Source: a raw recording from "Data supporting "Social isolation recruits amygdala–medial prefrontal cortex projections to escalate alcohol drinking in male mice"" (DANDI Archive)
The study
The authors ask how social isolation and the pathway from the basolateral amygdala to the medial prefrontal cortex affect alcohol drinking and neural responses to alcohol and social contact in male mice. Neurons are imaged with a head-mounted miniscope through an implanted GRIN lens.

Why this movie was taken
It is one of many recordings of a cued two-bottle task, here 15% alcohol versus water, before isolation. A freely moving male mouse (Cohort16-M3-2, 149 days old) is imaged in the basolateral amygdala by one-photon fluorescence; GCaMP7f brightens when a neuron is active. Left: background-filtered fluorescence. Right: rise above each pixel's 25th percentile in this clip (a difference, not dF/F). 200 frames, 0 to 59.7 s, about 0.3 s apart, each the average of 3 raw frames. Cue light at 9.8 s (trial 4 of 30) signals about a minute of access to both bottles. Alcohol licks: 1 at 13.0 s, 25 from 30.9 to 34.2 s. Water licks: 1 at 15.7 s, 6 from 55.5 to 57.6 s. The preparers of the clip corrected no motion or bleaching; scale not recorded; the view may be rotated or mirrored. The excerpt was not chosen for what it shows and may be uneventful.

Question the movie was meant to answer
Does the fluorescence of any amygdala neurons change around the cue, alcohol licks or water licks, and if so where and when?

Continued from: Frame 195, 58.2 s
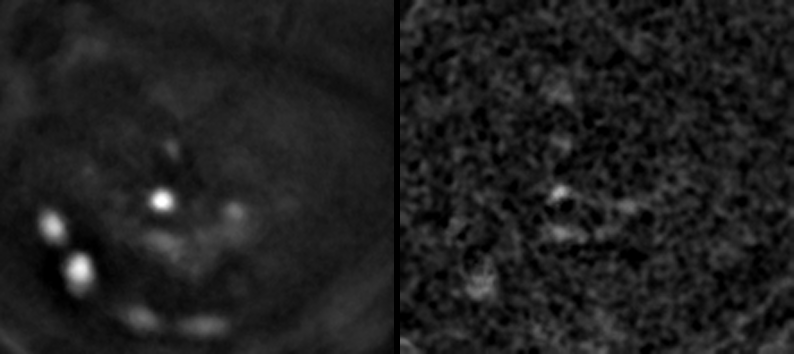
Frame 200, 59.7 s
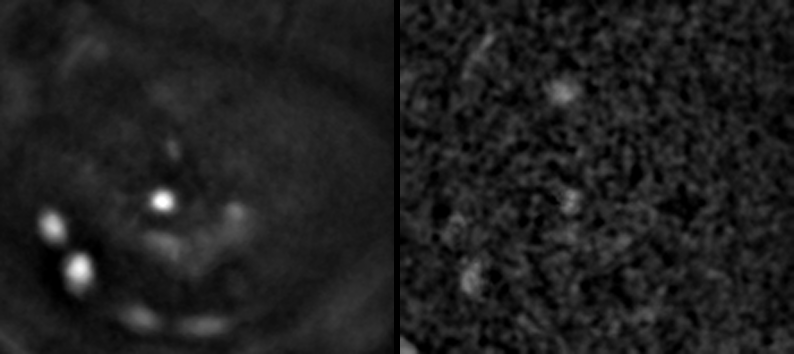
The soft-source neuron beyond the small faint one probably fires about a second after drinking stops, so the slight rise at 58.2 s now looks like the start of a real transient. It brightens sharply at 58.5 s, 0.9 s after the last water lick, then falls to about half but is still raised at 59.7 s. That suits a short burst followed by calcium clearance. The elongated source near the lower lens margin steps up in the same frame and halves by 59.1 s, while the outlying neuron stays quiet, so that source can be active without it. The central cell's weak crescents rotate without matching either decay, which argues against movement as the whole cause.

This is the third clear rise of the soft source after licking, following water, alcohol and now water, so a link to leaving the spout or to a delayed consequence of drinking is possible rather than to one fluid. Several facts weaken it. No rise followed the 13.0 s lick, probably the same cell fired before it, at 12.6 s, and weaker rises came at 53.4 s, before the water bout, and at 55.8 s, as it began. Coincidence remains possible, and one trial cannot establish a cue or lick response.

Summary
Basolateral amygdala neurons help assign value to cues and outcomes; when they spike, calcium enters and GCaMP7f brightens, then dims as calcium is cleared. Here activity was sparse. One outlying neuron fired in recurrent bouts: briefly with a peak at 5.7 s, from 7.8 s to about 14.4 s with its sharpest rise at 11.1 s, from 21.6 to 28.2 s in three bursts, from 39.0 to about 50 s with a burst at 46.8 s, and from 53.4 to 55.2 s. A soft, probably deeper neuron brightened at 12.3 to 14.7 s, 17.4 to about 22.5 s, 35.1 to 38.7 s and from 58.5 s to the end, more weakly at 53.4 and 55.8 s, always in the same place. A blurred source beside the central cell had two parts: the upper probably fired around 11.1 to 12.6 s, the lower from 17.7 s, fading by 27 s. An elongated source near the lower lens margin often rose with the outlying neuron but sometimes without it, as an out-of-focus cell or neuropil would. The three brightest cells showed no clear transient. Repeated, non-uniform tissue displacement gave them bright-dark pairs, while whole-soma rises that outlasted it are better evidence of firing.

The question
Partly answered. Fluorescence changes in at least two probable neurons, and probably in two or three further blurred sources, but no cue or lick response is established. After the 9.8 s cue, the outlying neuron and the upper part of the blurred source step up at 11.1 s and the soft neuron peaks at 12.6 s, all before the first alcohol lick at 13.0 s; the outlying neuron was already active before the cue. No clear transient begins in any frame of the alcohol bout; the upper edge neighbor brightens slightly at its onset, but displacement largely accounts for that. In the water bout the only rise is a weak one of the soft neuron at 55.8 to 56.1 s. The soft neuron rises clearly after water (17.4 s), alcohol (35.1 s) and water (58.5 s). One trial and uncorrected motion prevent attribution to cue or fluid.

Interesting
First, the soft neuron rose about one to two seconds after the last lick in three of four licking episodes, with either fluid. It could signal leaving the spout or a delayed consequence of drinking; during early cue-reward training in mice, activity of basolateral amygdala CaMKIIα neurons also followed reward retrieval (PMC7529459). Confidence is low: it missed the 13.0 s lick, fired before it, and rose weakly before and during the last water bout. Align motion-corrected activity to last licks and video-scored departures across all 30 trials, against shuffled times.

Second, the outlying neuron fired in bouts lasting up to about ten seconds, away from drinking: it stayed at baseline throughout the 25 alcohol licks and had nearly lost its signal when the water licks began. It may track exploration, approach or arousal, or be suppressed by consumption. I am fairly sure of the bouts, not of their meaning. Compare activity with tracked behavior and lick-free periods.

Third, the three brightest cells stayed steady, apart from dimming of the edge pair during the large displacement of the first seconds. They could be quiet, indicator-overloaded or tonically active; subtracting a baseline hides constant firing. Confidence is moderate for steadiness, low for cause. Test with longer recordings, a strong stimulus and histology for GCaMP level and cell type.

